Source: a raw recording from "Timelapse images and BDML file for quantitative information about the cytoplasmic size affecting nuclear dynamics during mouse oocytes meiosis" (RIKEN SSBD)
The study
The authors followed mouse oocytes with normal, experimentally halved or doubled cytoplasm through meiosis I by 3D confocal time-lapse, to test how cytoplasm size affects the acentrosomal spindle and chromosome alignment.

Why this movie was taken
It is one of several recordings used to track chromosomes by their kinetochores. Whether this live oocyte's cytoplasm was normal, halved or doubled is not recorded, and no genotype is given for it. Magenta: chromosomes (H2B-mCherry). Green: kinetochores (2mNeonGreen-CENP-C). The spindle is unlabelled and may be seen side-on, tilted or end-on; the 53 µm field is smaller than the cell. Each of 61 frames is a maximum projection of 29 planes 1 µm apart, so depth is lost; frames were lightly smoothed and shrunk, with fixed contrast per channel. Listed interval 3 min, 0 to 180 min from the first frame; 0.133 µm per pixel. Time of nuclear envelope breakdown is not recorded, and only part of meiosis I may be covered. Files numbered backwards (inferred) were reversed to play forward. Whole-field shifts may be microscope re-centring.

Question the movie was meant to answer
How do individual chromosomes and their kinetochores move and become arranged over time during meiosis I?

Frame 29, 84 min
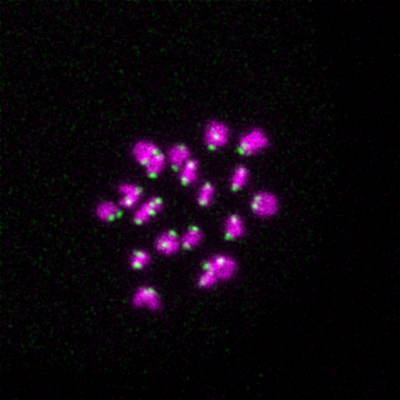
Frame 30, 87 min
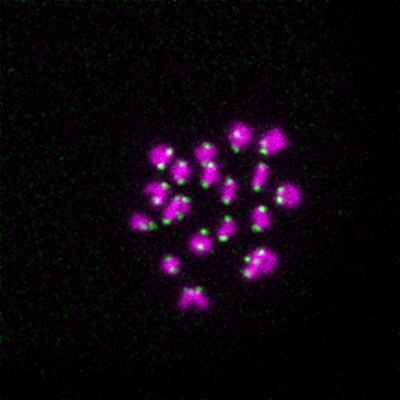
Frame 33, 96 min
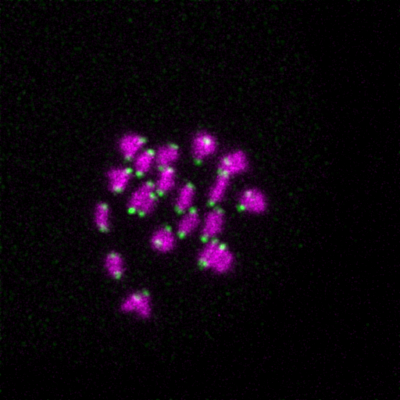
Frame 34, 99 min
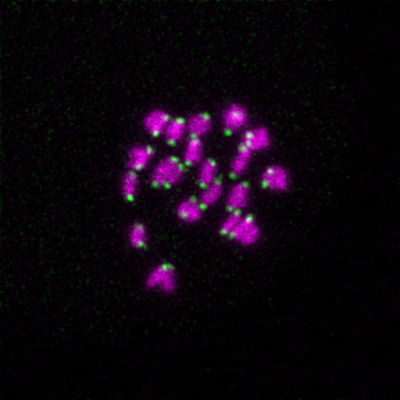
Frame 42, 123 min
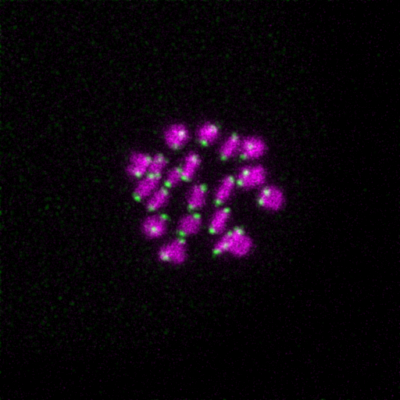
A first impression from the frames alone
Inner bivalent axes swing and return while the rim turns little or in the opposite sense. Seen: inner axes lean together by about 20° until about 114 min while the rim turns only about 3°; they then swing back as the rim turns about 8° the other way. Axes at the right swing 30-45° and mostly return around 69-81 min, and row axes turn 20-25° against 5-13° for the rim at 171-180 min. Inference: inner microtubule bundles may shear or splay inside a poorly focused acentrosomal spindle, through pole or MTOC rearrangement. The partial return suggests an elastic or oscillating element. Tilt in depth could contribute.

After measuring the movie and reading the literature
Chromosome pairs swing together, probably by spindle tilting
In this mouse egg the paired chromosomes swing their axes together, at the centre and at the edge of the group alike, and the mismatch with the group's outline is probably what a tumbling spindle looks like when its depth is flattened into one picture.

The direct test, a 3D rotation measured from the z-stack, cannot be run: only projections are available. Two indirect tests of tilt also failed: tilt from chromosome centres alone did no better than shuffled tilt, and the expected shear of the outline was not significant. What follows is therefore firm on what swings and only probable on why.

In meiosis I each bivalent has a kinetochore at each end, so the line between them shows its axis. The first reader saw inner axes swing and return while the rim hardly turned, and proposed elastic shear of inner microtubule bundles.

The swing is seen. In frames 34-42, inner axes lean by 16-21 degrees and about two thirds returns. The layout of centres turns differently, in the opposite sense at frames 40-41.

The inner-rim contrast probably arose from comparing inner axes with rim positions. Rim axes lean 14.6 degrees when inner axes lean 15.7 (7 rim, 5 inner bivalents); 7 of 8 overlapping windows show no detectable difference, although differences of 5-10 degrees could hide. In 16 of 16 large swings in this movie, inner and rim turn the same way, and their difference is no larger than for random splits (p=0.36, 39 usable intervals). Other oocytes give 11/11, 4/4 and 1/1. Evidence against: one window is marginal; frames 24-25 are not shared, and L2 shows an inner-rim difference in size beyond random splits (p=0.011). Outer rods also turn unevenly around frame 27. One lower-left bivalent, left out because it was joining the group, swung 57 degrees.

Why do axes and layout disagree? Flattening an inclined spindle could produce this: tilt swings projected axes and moves the outline differently. In frames 34-42, 3D rigid rotation predicted held-out positions better than in-plane rotation (4.1 against 6.3 pixels) and than rotation plus shear (5.7), in 6 of 6 splits. On simulations with shear but no tilt it did not win. Against it, shear without tilt fits the axes slightly better (4.8 against 5.1 degrees median), and about 10 degrees of mean axis swing remains after the 3D fit. Tilt was tested in this one interval only.

Seen: shared swings in the counted intervals. Untested: cause, elasticity, poles and microtubules, none of them labelled. The source paper could not be opened. The nearest opened work, PMC12457643, concerns inner-region stretching and KIF11 dose, not swings. I judge the reported contrast a comparison and projection artefact, with tumbling the main cause at about 70%; a small collective rocking remains possible.

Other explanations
(1) Collective shear of axes against the layout through pole or MTOC change, same for inner and rim: about 18% as main cause, likely as a minor addition. For: 2D plus shear fits held-out axes slightly better than 3D alone (4.8 vs 5.1 deg median, 6.3 vs 8.7 rms) and the residual swing after 3D. Against: positions, 6 of 6 splits. (2) Shear of inner bundles only with elastic return: about 5% in this movie. Against: 16 of 16 large swings shared, random-split p=0.36, return partial. For: the 34-40 window and L2's p=0.011. (3) Independent chromosome movement and congression, such as the bottom bivalent joining by frame 41: adds residuals; about 7% as main cause. (4) Mis-pairing: M, N, I and F are ambiguous in some frames; clear pairs L, R and B also swing. Whole-field shifts cannot rotate axes.

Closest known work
Nearest opened: PMC12457643 (passages), same laboratory and organism. Same: inner and outer regions of the oocyte spindle compared; 3D positions converted to plate/spindle-axis coordinates, which would remove tumbling. Different: it concerns oscillation (citing Takenouchi 2024), stretching and KIF11 dose, not axis swing. Left as new: only a possible small collective rocking, untested. PMC6063951 (passages opened): single driving bivalents rotate relative to the spindle axis; here axes move together. PMC9235856 (passages opened): mitotic spindle twist; not oocyte swing. PMC5797964, PMC4501430 and PMC6959240 (abstracts only): HSET, MTOC sorting, spindle migration.

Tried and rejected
Centres-only tilt: no better than shuffled. Layout-shear prediction: right sign, not significant. Automatic single-kinetochore linking gave only 20 full tracks in frames 34-42, so pairs were hand-corrected. Automatic pairing lost 21 of 60 main-movie intervals, perhaps favouring orderly ones. H, J and K omitted because kinetochores merge; P and E left out of fits for gaps; S (90 to 33 deg while joining the group) left out of inner-rim tests and the fits, a choice that favours my reading: with S the inner mean reaches -26 deg by frame 39 against -14 for the rim.

